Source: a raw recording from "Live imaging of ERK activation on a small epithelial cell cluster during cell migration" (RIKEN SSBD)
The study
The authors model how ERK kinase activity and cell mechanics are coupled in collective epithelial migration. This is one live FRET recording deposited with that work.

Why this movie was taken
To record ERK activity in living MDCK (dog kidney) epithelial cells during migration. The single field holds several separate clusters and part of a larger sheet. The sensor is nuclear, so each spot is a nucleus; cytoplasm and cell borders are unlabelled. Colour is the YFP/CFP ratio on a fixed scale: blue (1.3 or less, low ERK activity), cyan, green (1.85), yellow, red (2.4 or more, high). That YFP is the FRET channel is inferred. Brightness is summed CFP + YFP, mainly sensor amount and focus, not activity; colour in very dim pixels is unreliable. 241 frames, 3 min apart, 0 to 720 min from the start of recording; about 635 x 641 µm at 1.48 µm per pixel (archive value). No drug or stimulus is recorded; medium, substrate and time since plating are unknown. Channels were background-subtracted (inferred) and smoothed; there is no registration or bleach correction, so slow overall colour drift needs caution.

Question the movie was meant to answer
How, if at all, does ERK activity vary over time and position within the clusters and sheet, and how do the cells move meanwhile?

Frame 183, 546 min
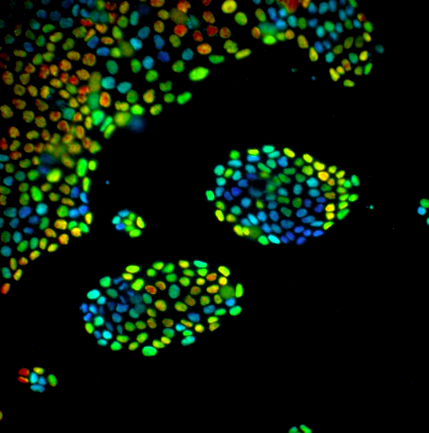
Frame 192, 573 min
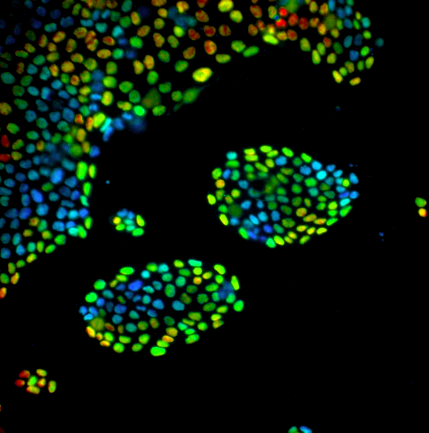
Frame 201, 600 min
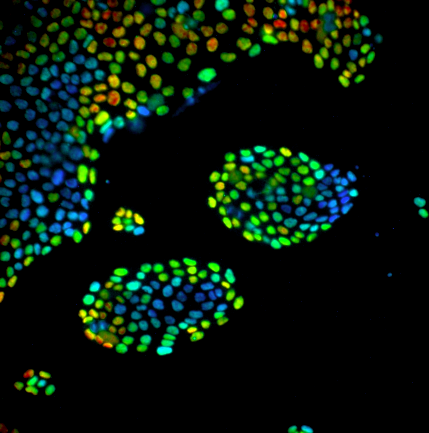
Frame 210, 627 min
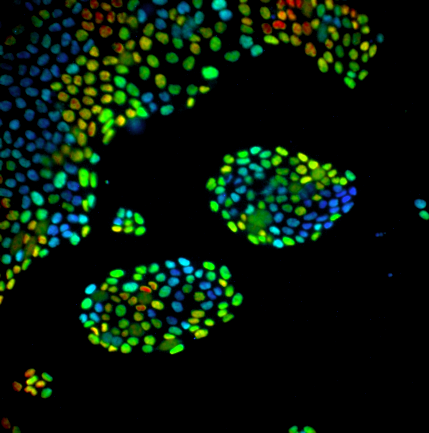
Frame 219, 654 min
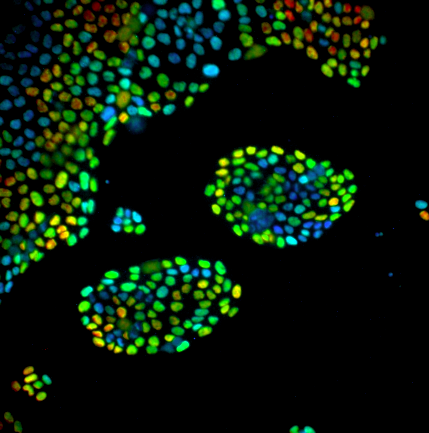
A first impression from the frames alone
Margin cells appear to shift from pulsing to sustained intermediate ERK late in the movie. Around 171-228 min whole stretches of the concave margin and of the upper island's edge were fully low. From about 534 min a pair of bright margin nuclei at the lower concave margin stays intermediate almost continuously while the rows behind go from high (534-555) to low (573-615), high (654) and low again (699-720). Both islands also show an intermediate rim around low interiors at 678-720 min. Inference: edge cells may become tonically active through stretching or maturation, while interior cells remain excitable. The earlier statement that no position is permanently high remains true over twelve hours but hides this possible late change.

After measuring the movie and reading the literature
Many island rim cells stop fully losing ERK
In the last two hours of a twelve-hour movie, about half of the tracked cells on the rims of two kidney-cell islands (13 of 23) no longer dropped properly to low ERK activity, against 1 of 26 tracked cells inside, although the rim cells kept pulsing weakly.

The decisive tests cannot be run: there is one movie and no inhibitor, force or membrane readout, so the cause is open. A test that could be run, following the same cells early and late, came out against edge specificity: swings became shallower in 6 of 9 upper and 4 of 7 lower rim nuclei, but also in 7 of 10 lower interior nuclei.

What remains is a population difference in the two islands. MDCK cells normally switch ERK on and off in pulses. At 240-360 min only 3 of 30 rim nuclei avoided dropping properly low. At 480-600 min it was 16 of 31, and at 600-720 min 13 of 23. Interior nuclei gave 1 of 24, 7 of 31 and 1 of 26. Around the perimeter, the spread of ERK values fell in 12 of 12 upper and 8 of 9 lower rim sectors, and the floor rose in 11 of 12 and 8 of 9, more than inside. The second row changed less. The reader's pair at the concave sheet margin was low near 200 min and never below 1.5 after 534 min, though a neighbour still dropped.

The claim has to be narrower than the reader's. Rim cells do not become constant: they pulse as often, with less depth. The lower rim was already partly sustained at the start (7 of 15), lost this, and regained it, so slow fluctuation is a serious rival. The upper interior had 5 of 12 never low at 480-600 min, and few tracks at the end. The sheet rose everywhere near 300 min, without a clear edge-specific change.

The movie is a single field shown as a colour-coded ratio of smoothed channels, with no sign of repeated frames; whether each frame is one plane or a projection is not stated. Mixing of neighbouring nuclei is unlikely to be the cause: a 3x3 core readout and extra blur give the same result. Nor do brightness or bleaching explain it, since island interior peaks hold and brightness cuts do not remove it.

Stretch is weakly supported. The lower island spread by a quarter, but the upper one grew 5% and changed too; rim spacing was flat. A persistent edge input is possible but untested.

The source paper mentions sustained ERK at a wound front, and a later paper at wound margins. What is left is the late appearance at rims of unwounded islands, as far as ten searches and partial reading can tell.

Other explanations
1. Slow fluctuation of wave timing in two islands. For: lower rim 7/15 never low at 0-120, then 3/15, 1/12, then 4/9, 8/10, 6/10; one movie. Against: upper rim rises from 1/12 and 0/14 to 8/21 and 7/13. About 35%.

2. Field-wide change at about 300 min (medium, light, wave sweep). For: sheet margin and interior rise together; low-fraction fall not edge-specific. Against: island interiors keep SD. Contributor, about 35%.

3. Loss of large waves running round the upper rim. For: sloping angle-time bands that fade late, judged by eye only (a check picture). Against: peak rate steady. Not separable from the main reading; about 30%.

4. Stretch or spreading. For: lower island grew 25% in area and rim nuclei went from 97 to 120 px. Against: upper island grew 5% yet also changed; rim spacing and nuclear elongation flat. Force was not measured. About 20%.

5. Bleaching, brightness, smoothing, projection or segmentation. Against: island interior peaks hold, effect survives brightness and depth cuts, 3x3 core readout and extra blur. About 5%.

Rivals 1-4 can overlap.

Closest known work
NEAREST: PMC7892579 (source paper; opened). Same: nuclear ERK FRET sensor, MDCK; states a sustained ERK region at a wound leading edge. Left as new: rims of unwounded islands, late timing, and floor and spread compared with the interior.

PMC12782426 (opened in passages): sustained ERK frequently observed at wound margins; front cells follow a different motion rule. Differs: wounds; no gradual change in passages read.

PMC8548211 (opened in passages): waves start from leader cells, EGFR ligands needed. No edge floor in passages read.

PMC12377714 (opened in passages): pulsatile activation from leaders, front-biased Ras. No sustained-edge transition in passages read.

PMC6220176 (opened in passages): frequent protrusion gives sustained ERK in single cells; a candidate mechanism.

PMC9573968 (review, opened in passages): peaks can merge and raise the baseline; raised baseline with attenuated peaks after oncogenic activation.

PMC5988836 (not opened; abstract): sustained versus pulse-like modes in intestinal epithelium. Leads not read: Hino 2020, Boocock 2021, Matsubayashi 2004 and, from memory, HGF-ERK feedback in leader cells.

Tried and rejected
Low-fraction as sole evidence: falls in interiors too. Same-cell tests, four versions: not edge-specific. Track-label permutation (amplitude p<0.001, islands pooled): treats neighbouring tracks as independent and has only 3 late upper interior tracks, so sectors are preferred. Overlapping windows gave up to 74% never low; replaced by separate windows. First concave box (x<100) missed the pair, widened; the two nuclei could not be separated. Margin-interior coupling: no consistent trend (upper r 0.27, 0.48, 0.41; lower 0.20, 0.34, 0.15), so decoupling is not shown. Small all-edge clusters: small1 low fraction 0.12, 0.18, 0.09, no change; small2 0.32, 0.08, 0.00 but few nuclei. Not runnable: other movies, inhibitors, force, raw unsmoothed channels.

